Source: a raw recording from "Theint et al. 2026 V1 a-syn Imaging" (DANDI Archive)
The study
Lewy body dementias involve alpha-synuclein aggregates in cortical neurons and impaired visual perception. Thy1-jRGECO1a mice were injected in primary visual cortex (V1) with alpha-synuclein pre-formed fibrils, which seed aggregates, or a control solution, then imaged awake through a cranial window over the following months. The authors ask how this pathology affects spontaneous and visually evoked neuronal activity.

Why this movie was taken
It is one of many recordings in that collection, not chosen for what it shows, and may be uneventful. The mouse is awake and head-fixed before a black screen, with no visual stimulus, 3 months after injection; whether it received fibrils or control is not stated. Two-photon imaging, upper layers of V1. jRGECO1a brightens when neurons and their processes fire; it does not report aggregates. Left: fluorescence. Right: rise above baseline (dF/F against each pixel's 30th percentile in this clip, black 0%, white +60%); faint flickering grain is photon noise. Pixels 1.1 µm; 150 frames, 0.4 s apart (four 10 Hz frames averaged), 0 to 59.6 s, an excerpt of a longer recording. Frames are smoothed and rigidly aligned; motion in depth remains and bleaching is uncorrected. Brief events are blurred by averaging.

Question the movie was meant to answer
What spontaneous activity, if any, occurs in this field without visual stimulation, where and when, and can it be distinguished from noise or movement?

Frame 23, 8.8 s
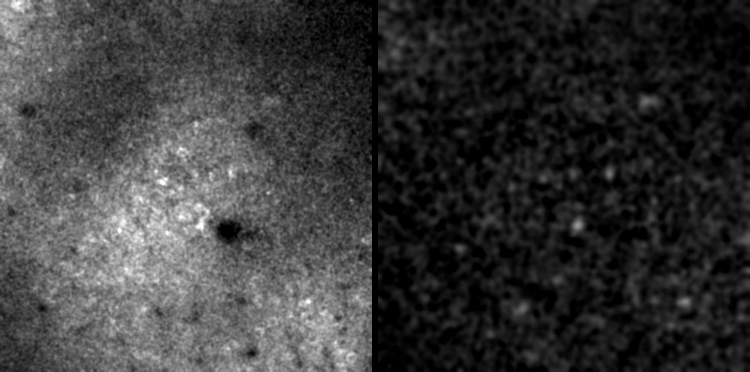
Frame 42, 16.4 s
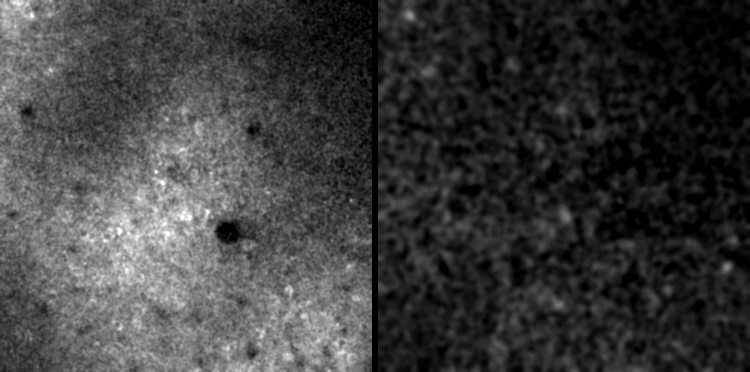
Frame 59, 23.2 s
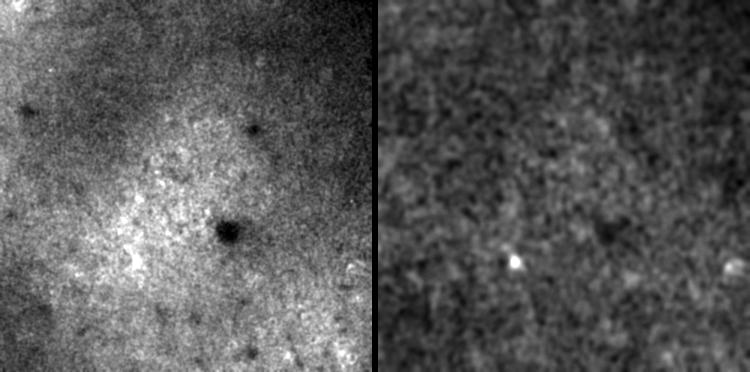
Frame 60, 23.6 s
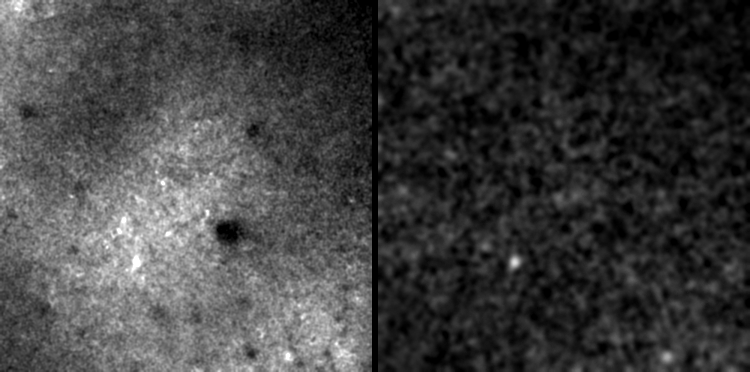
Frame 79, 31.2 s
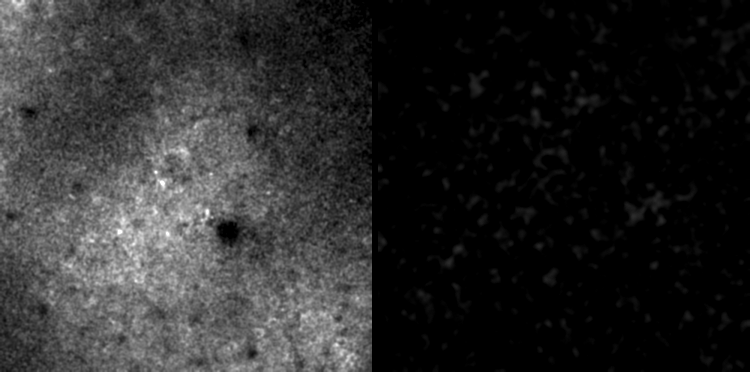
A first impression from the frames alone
Two-second calcium plateau in one repeatedly active cell. Seen (notes, with the 20.4 s frame): the site climbs from 18.8 s, stays about 40% up until 20.4 s and is gone by 21.2 s, while the surrounding neuropil rises and falls on its own. It is also raised at 4.8, 7.2, 14.0, 16.8 and 23.6 s. Established: in V1 of Thy1-jRGECO1a mice the signal halves in about 110-180 ms, so the plateau cannot be slow clearance after one burst. Inference: sustained spiking is likeliest, and a dendritic plateau potential is possible if the profile is a process. Since the study concerns altered excitability, an unusually active cell matters, but treatment is unknown and one cell cannot show an effect.

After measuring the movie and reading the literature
One neuron's two-second calcium rise, probably ordinary
One nerve-cell-sized spot in the mouse visual cortex really does stay bright for about two seconds, but its flat top comes from the display running out of range, and rises at least as long occur in all five other recordings opened, so it is probably ordinary repeated firing.

What cannot be tested here comes first: there is no native 10 Hz trace, depth stack, spike recording or treatment label. The finding is one event in one cell.

The brightening is real. A round, soma-sized spot near the lower edge rises from about 18.4 s, is brightest from 19.2 to 20.4 s and has nearly gone by 21.2 s, while the tissue around it stays near baseline. The five briefer rises listed by the first reader are all present, with another at 47.2 s. A size of about 9-12 µm and no elongated extension favour a cell body over a dendrite.

The 'plateau' is not established. In its four brightest frames both panels are saturated at the spot, so the display made the flat top and hid the height. Averaging four raw frames could also merge separate bursts into one hump, and the excerpt shows one minute of a five-minute recording. At the rim, where pixels never saturate, the signal is 0.29, 0.25, 0.29 and 0.19 in frames 49-52, then 0.08, against a noise SD of 0.026.

Sustained drive fits that rim trace well. With the half-decays published for this indicator in V1, 110-180 ms under anaesthesia, 1.5-1.6 s of drive gives chi-square about 9 for 11 points. A burst of 0.2 s or less cannot do better than 33 at any decay tried. Repeated spiking is the natural inference, about 70%; it was not recorded.

Some evidence goes against it. When the site is bright, the surroundings look slightly less like their average (r about -0.25, also outside the event), and only 2 of 50 active sites show this more strongly. A small change of focus may contribute. It is unlikely to be the whole cause: the effect is weak, lateral shifts are 0.3 px or less, frames 51-52 are bright at ordinary similarity, and poorly matched later frames do not brighten the site.

Events of 2 s or more occur in all five other movies, at 2 of 19, 14 of 107, 12 of 205, 19 of 250 and 5 of 117 sites, against 1 of 50 here; sign-inverted controls give 0-2 sites per movie. They are a minority, but this cell is not exceptional. It is silent in the gratings clip of the same field, possibly because the plane differs slightly.

Irregular spontaneous firing in awake cortex is known. A plateau potential is possible, as in L2/3 slices under muscarine, but nothing singles it out. Fibrils raised transient frequency in S1 elsewhere and the source title says hypoactivity; one cell of unknown treatment speaks to neither. The source text was unavailable. Interest is low.

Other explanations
1. Motion in depth, wholly or as a contributor (about 15%, raised from 5%). For: brightness at the site goes with lower similarity of the surroundings (r about -0.25, outside the event too; only 2 of 50 sites more negative), and frames 48 and 50 are among the least similar. Against: the link explains about 6% of frame variance, frames 51-52 are bright at ordinary similarity, and in the later part of the clip the 15 least similar frames do not brighten the site (0.031 against 0.026). Animal movement that accompanies firing would give the same correlation.

2. Slow clearance after one burst (about 8%): disfavoured by the rim fit, chi-square 33 at best against 9. Simple kernel only; indicator saturation in the cell was not modelled.

3. Plateau potential (about 5%): L2/3 somatic/basal plateaus lasting seconds occur in rat slices under muscarine. Calcium alone cannot separate this from spiking; the flat top that suggested it is clipping.

4. Noise, bleaching or global neuropil swing (about 2%): rim signal is over 7 SD, ring flat; 0 inverted runs in this movie.

5. Alpha-synuclein-related hyperexcitability: not testable; treatment unknown, one cell.

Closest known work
Nearest: PMC4492006 (opened in part), spontaneous firing of superficial pyramidal neurons in awake rats is irregular (CV above 1). Same kind of activity; differs in species and indicator, and the passages read do not give a 2 s event in one cell. Nothing is left as new beyond this single example.

PMC6181368 (opened in part): Thy1-jRGECO1a in V1, half-decay 110-180 ms; evoked responses under anaesthesia.

PMC8376248 (opened in part): spontaneous L2/3 activity in awake mouse visual cortex, GCaMP; ensemble focus.

PMC8643497 (opened in part): fibril-injected mice show higher transient frequency and amplitude in awake S1; differs in area, injection site (striatum) and time (9 months); treatment here unknown.

PMC11630621 (opened in part): plateau potentials lasting seconds in rat prefrontal L2/3 slices under muscarine; electrical recording.

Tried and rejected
Reading plateau height from either panel: rejected, both clip in frames 49-52. A short burst with slow decay: poor fit to the unclipped rim. Lateral movement: rejected. Change of focus: first judged unlikely, then found weakly correlated with the site, so kept as a rival. Another structure with the same course: maximum r 0.45. 'Longer rises are common in other mice', from the first version, was narrowed: they are a minority of sites, and runs touching the clip's ends, including the 19-frame one in a check, were dropped. The other same-mouse spontaneous movie could not be used for the same cell (registration correlation 0.15).

